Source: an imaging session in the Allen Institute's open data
# Neurons that detect conflicting motion, around a silent core in mouse visual cortex

One neuron in this mouse's primary visual cortex (V1) ignores a small patch of moving dots, whichever way the dots go. It also ignores a whole screen of dots moving together. But when the patch moves left while the rest of the screen moves right, its fluorescence nearly triples. About thirty neighbours behave in a similar way, most of them less sharply. They appear to signal disagreement between an object and its background.

They do so in an unexpected setting. In the middle of the imaged tissue, about 200 µm down, lies a disc of small, bright, almost unresponsive bodies that looks like a lesion. The neurons above it still see.

## The system and the experiment

V1 holds a map of visual space. Each neuron is driven from a small region, its receptive field, and is modulated by what surrounds that region. In the textbook circuit, the thalamus drives layer 4, and layer 4 drives layers 2 and 3 above it. Those upper layers also receive sideways connections and feedback from higher areas, which supply context.

A seven-month-old female mouse watched a screen for 69 minutes with her head fixed and no task. Her neurons, excitatory and inhibitory alike, carried the calcium indicator jGCaMP8s, concentrated in their cell bodies. Eight planes, each 400 µm square and nominally 33 to 248 µm deep, yielded 2,993 neurons after likely duplicates were removed. Activity is given as ΔF/F, the fractional change in fluorescence.

Small gratings first mapped receptive fields. Large gratings and blank screens followed, and then 51 minutes of moving dots, in 2,024 one-second trials separated by half-second gaps. Dots filled a central patch roughly 25° wide, or the whole screen, or the patch and its surround with different directions. The patch took eight directions and its surround four; the surround was never shown with an empty centre. The share of dots moving together, called coherence, was 100%, 60% or occasionally zero.

Of the neurons, 82% responded to dots, meaning that their activity differed among the displays more than shuffled trials allow. Receptive fields were about 20° wide and clustered near the patch's lower edge, so most cells saw more surround than patch. Accordingly, 65% were sensitive to the surround's direction and only 11% to that of the patch within it. Timings use the true stimulus onset, one second before that logged. No running or eye measurements were available.

## 1. A disc of tissue about 250 µm wide is almost silent

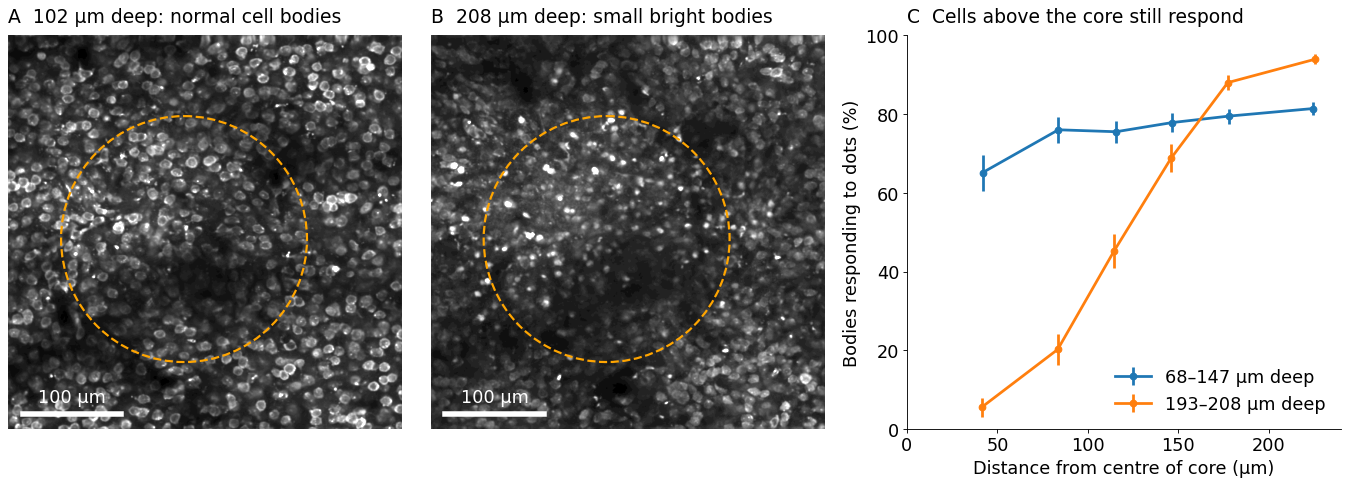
At depths of 193 and 208 µm, only 13% of the 190 fluorescent bodies within 100 µm of the core's centre responded to dots. In the same planes, 93% of the 551 bodies more than 170 µm away did. The transition lay at a radius of about 125 µm (dashed circle). Bodies in the core were smaller, 7.3 µm across against 9.2 µm, and were solid bright spots rather than ordinary cell profiles. Recognisable cell bodies were also scarce just above and below, at about half the outlying density at 166 µm and 40% of it at 248 µm.

Poor visibility does not explain the silence. Part of the core is dim, but its bodies were on the whole brighter than those outside. Only 10% of its bright bodies responded, whereas 95% of the dimmer half of the outlying bodies did. Nor did the silence spread while the mouse watched the dots: the responsive share was the same in the first and last quarters.

Shrunken, bright, unresponsive bodies are what dead cells or their debris would look like, although no histology confirms this. The cause is a guess. The core is centred only 22 µm from the middle of the imaged field, which raises the possibility of laser heating in an earlier session. Sustained illumination at this wavelength is known to injure cortex above roughly 250 mW (Podgorski and Ranganathan, 2016), but the absolute power used here is unknown. A small vascular injury is another candidate.

## 2. Neurons above the core keep their place in the visual map

If each column of cortex depended wholly on the cells beneath it, the core should cast a blind spot upwards. It does not. At depths of 68 to 147 µm, 75% of the 238 neurons directly above it responded to dots (two-thirds over its very centre), against 84% of outlying neurons. Half had a detectable receptive field, against 61%. Those fields were 20° wide in both groups, and they sat as close to their expected positions as fields elsewhere. The map ran smoothly over the core, advancing about 9° per 100 µm in the horizontal direction of visual space and 4° in the vertical.

The overlying cells may not be unharmed. Their largest calcium signals were about a fifth smaller than those of equally bright outlying cells. That deficit was uneven, and it nearly vanished in one quadrant, so optics may contribute.

The likely reason for their resilience is convergence. An upper-layer neuron draws on inputs spread over hundreds of micrometres, and the responsive rim covers overlapping parts of visual space. Direct thalamic input could also help. One session cannot tell whether these cells were spared or have recovered.

## 3. A few neurons respond most when patch and surround disagree

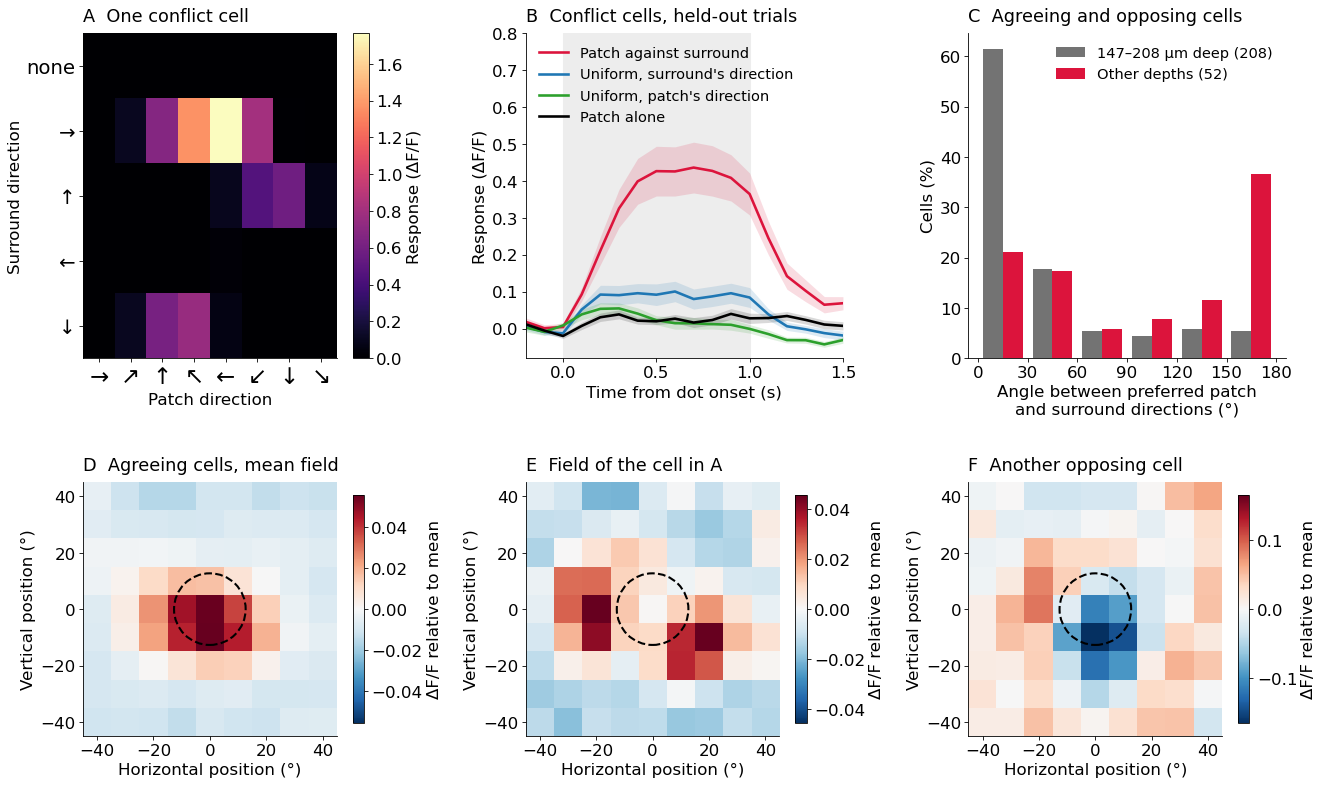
Sixty-eight neurons, 2.3% of the total, responded more to some fully coherent pairing of patch and surround than to the patch alone or to a uniform screen moving in either of the two directions. Shuffled trials produced no such cells. The criterion is strict, and a slightly looser one admits 129, against about two by chance. Call them conflict cells. About half gave at least twice as much to their best pairing as to any lone patch or uniform screen.

The effect is large. The strongest cells, chosen on half the trials and measured on the other half, gave 0.38 to their preferred pairing (panel B). They gave 0.03 to the patch alone, 0.02 to a uniform screen moving in the patch's direction, and 0.09 to one moving in the surround's direction. The pairing thus evoked about three times the sum of lone patch and uniform background. The extra response reached half its size in about a quarter of a second and lasted as long as the dots.

The neuron from the opening paragraph, 102 µm deep, is an extreme case (panel A). It gave 1.8 to a leftward patch on a rightward surround, and no more than 0.03 to any lone patch or coherent uniform screen. Its preferred patch direction shifted with the surround, towards down when the surround moved up and towards up when it moved down. Yet it stayed silent whenever the surround moved left. It therefore signals roughly opposed motion over a broad but incomplete range of directions.

For 61 of the 68 cells, the best pairing had directions 135° or 180° apart, although such pairings made up only 43% of those shown. A mere boundary was a weak stimulus: a patch moving just 45° away from the surround evoked 0.13. Conflict cells made up 5.8% of neurons in the part of the map nearest the patch's centre and 1.3% in the part farthest from it. The surrounding neuropil, the mesh of fibres between cells, carried only 4% as much of the signal, so the response belongs to the cells themselves.

The average neuron showed only a trace of this. Opposite motion raised the population's response about 20% above that to uniform motion. Motion contrast is known to enhance responses in the mouse superior colliculus, even with V1 removed (Barchini and colleagues, 2018). Mice are nevertheless poor at using opposing motion to pick out figures regardless of texture, and their visual cortex showed no general code for such figures (Luongo and colleagues, 2023). The cells here fit both results. The signal is strong, but it is rare and tied to particular directions.

## 4. Some cells prefer opposite directions in patch and surround

Each neuron's preferred direction can be measured separately for patch and surround. Of 260 neurons tuned to both, 173 preferred directions within 45° of each other, and 43 preferred directions more than 135° apart. Only 44 fell in the range between, which is twice as wide. The opposing cells included 23 of the conflict cells.

The two kinds were arranged differently in depth (panel C). Agreeing cells made up 9.7% of neurons at 147 to 208 µm, but only 1.0% above and 2.5% below. Opposing cells were thinly spread throughout, at 1 to 3%. Agreement therefore dominated the middle planes by 155 cells to 21, while elsewhere opposition was just as common, 22 cells to 18. The middle planes also held the smallest cell bodies and, mostly, the smallest receptive fields. They resemble an input layer, although the nominal depths are shallow for layer 4 and damage may have distorted the layers.

The separate mapping with small gratings hints at a mechanism. Agreeing cells had ordinary compact fields overlapping the patch (panel D, where the dashed circle marks the patch). One field straddling the border is enough to explain them. A minority of opposing cells instead had displaced lobes or hollow centres (panels E and F show hand-picked examples). Eleven of the 43 responded significantly more to gratings around the patch than within it, compared with 7 of the 173 agreeing cells and about one in eight mapped neurons from the same part of the map. Six opposing cells showed the reverse, so a hollow field is not required.

Ring-shaped fields are known in layer 2/3 of mouse V1, where feedback from higher areas creates them (Keller, Roth and Scanziani, 2020). A plausible guess is that the hollow cells receive excitation from the surround and inhibition from the centre, both tuned to the same direction. Uniform motion would cancel itself, and reversing the patch would release the cell. If so, a surround with an empty centre should drive them too. Added excitation from the reversed patch, followed by a firing threshold, would explain the sharpest cases.

The opposing cells also shared a bias: 29 of the 43 preferred a roughly rightward surround, against a third of surround-tuned cells generally. Under this rig's usual geometry, rightward is front-to-back, the flow a mouse sees when moving forward. Such cells could flag objects that move against that flow, but that function is speculation.

## 5. Large fields suppress both patch cells and blank-screen cells

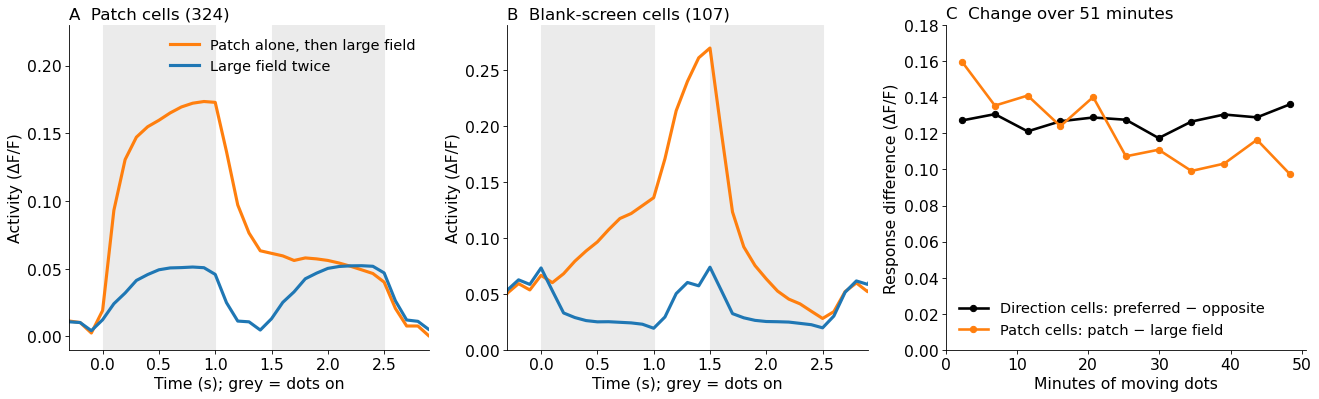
While 44% of neurons preferred a full screen of dots to the patch alone, 19% did the reverse. That looks like classic surround suppression, but the moments after the patch vanished revealed two opposite behaviours. They are the ends of a continuum, with about a quarter of these cells in between.

In 324 neurons, 11% of the total, activity rose with the patch and fell when it ended. These patch cells gave 0.17 to the patch and 0.025 to a uniform screen on held-out trials, a suppression of 85%. An oppositely moving surround barely rescued them (0.034), and incoherent dots suppressed them about as well. Only 15% were detectably tuned to the patch's direction. They report something small on an empty background; whether it must move was not tested. Their indifference to the surround's direction suggests pooled inhibition, such as somatostatin interneurons are known to supply (Adesnik and colleagues, 2012).

In another 107 neurons, activity rose when the patch disappeared. These cells preferred an empty screen, and the patch simply suppressed them less than a large field did. They averaged 0.19 on a grey screen and 0.21 on a black one, against 0.05 during the block of large gratings. In 77% of them, small gratings at their own place in the map tended to lower activity.

These blank-screen cells switched off quickly and recovered slowly. A large field halved their signal within 0.2 s, and in the following half-second gap they climbed back only to 0.07. In the gap after a lone patch they reached 0.27, above their level on a steady blank screen, which suggests an added rebound. They were most common in the two deepest planes, at 6 to 7% of neurons. Suppression by strong stimuli is known in VIP interneurons (Millman and colleagues, 2020), but the identity of these cells is unknown.

## 6. Coherence changes which cells are active, but not the total

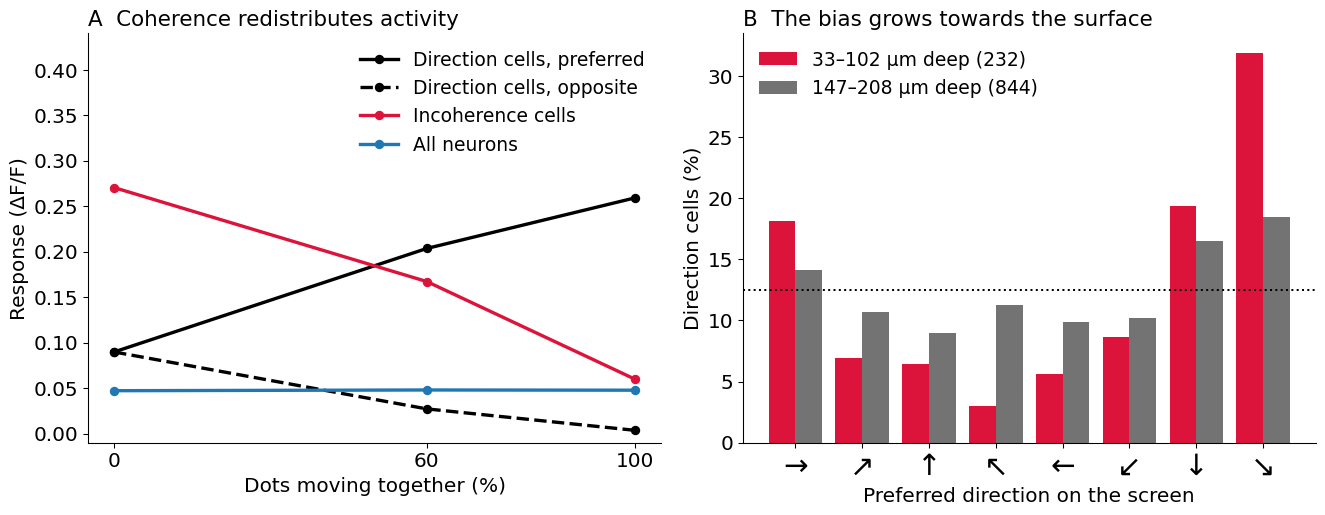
The average neuron's response to a full screen was 0.047, 0.048 and 0.048 at zero, 60% and 100% coherence, about a third of it background that even silent bodies showed. Large opposing changes hid beneath that constancy. Direction-tuned cells, 38% of the population, gave 0.09 to incoherent dots. Coherent motion raised this to 0.26 in their preferred direction and lowered it to almost zero in the opposite one. The steady total is what would be expected if inhibition scales with pooled activity. It could also arise simply because the number and speed of the dots never changed.

Sixty-three neurons preferred incoherent dots to every one of the eight coherent directions, whereas shuffles produced none. On held-out trials, such cells gave 0.27 to incoherent motion, 0.10 to their best coherent direction and 0.06 to the average one. They are related to the conflict cells: seven belonged to both groups, five times the overlap expected by chance. Conflict cells gave 0.13 to incoherent dots, twice their response to the average coherent screen. Incoherence cells, in turn, gave 0.12 when patch and surround were opposed and 0.06 when they differed by 45°. Both may be released when motion stops being uniform, with or without an object.

Direction preferences were lopsided, especially near the surface. In the upper three planes, 69% of direction-tuned cells preferred rightward, downward or the diagonal between them, where an even spread would give 38%. In the middle planes the figure was 49%. The difference persisted far from the core. The upper layers may draw selectively on their inputs, or receive a separate, biased stream from the thalamus.

Beyond this shared bias, neighbours had little in common. On a scale where 1 means identical preferred directions and 0 unrelated ones, cells 15 to 30 µm apart scored 0.07, and cells over 240 µm apart scored 0.04. Correlations between their trial-to-trial fluctuations, which include some shared neuropil signal, fell from 0.057 to 0.034 over the same range. This is the intermingled arrangement usual in mouse V1.

## 7. Direction signals hold steady while patch responses fade

Direction-tuned cells showed almost no adaptation from one trial to the next. Late in a trial they gave 0.192 if the previous trial had moved the same way and 0.188 if it had moved the opposite way. Their direction signal also held from the first quarter of the dots to the last (0.127 and 0.132). Conflict cells were similarly stable, giving 0.35 on early repeats and 0.38 on late ones.

Patch cells were the exception. Their preference for the patch over large fields fell by 26%, from 0.144 to 0.107 (panel C of the third figure). Drifting gaze is an unlikely cause, because cells on both sides of the map declined and agreeing cells signalled the patch's direction about as strongly as before. Habituation to a small, salient object is one possibility, and a slow change in arousal is another.

The silent core offers a caution about slow signals. The population's fluorescence waxed and waned together over minutes, which looked like a change in brain state. Yet the unresponsive bodies followed it closely, with a correlation of about 0.8, and in proportion to their brightness. Much of this slow signal is therefore probably optical, perhaps reflecting blood volume or small shifts in focus.

## What this tissue shows

In this one mouse, V1 carries several overlapping descriptions of a moving scene. Many cells report direction, about a tenth prefer a small isolated patch, a few percent prefer emptiness, and a few percent prefer conflicting motion, between regions or among dots. The cell types, and the wiring proposed for them, remain inferences.

The apparent lesion limits how far these fractions generalise, especially as it lies in the part of the map that sees the patch. Lost input is an unlikely source of hollow fields, because dips in receptive fields followed each cell's own place in the map, not the core's. Of the 68 conflict cells, 32 lay more than 170 µm from its centre, but no imaged cell was far enough away to count as an undamaged control. Eye movements driven by the dots could also shape some responses. Still, an orderly visual map and sharply selective comparisons of motion can persist within a few hundred micrometres of tissue that barely responds.

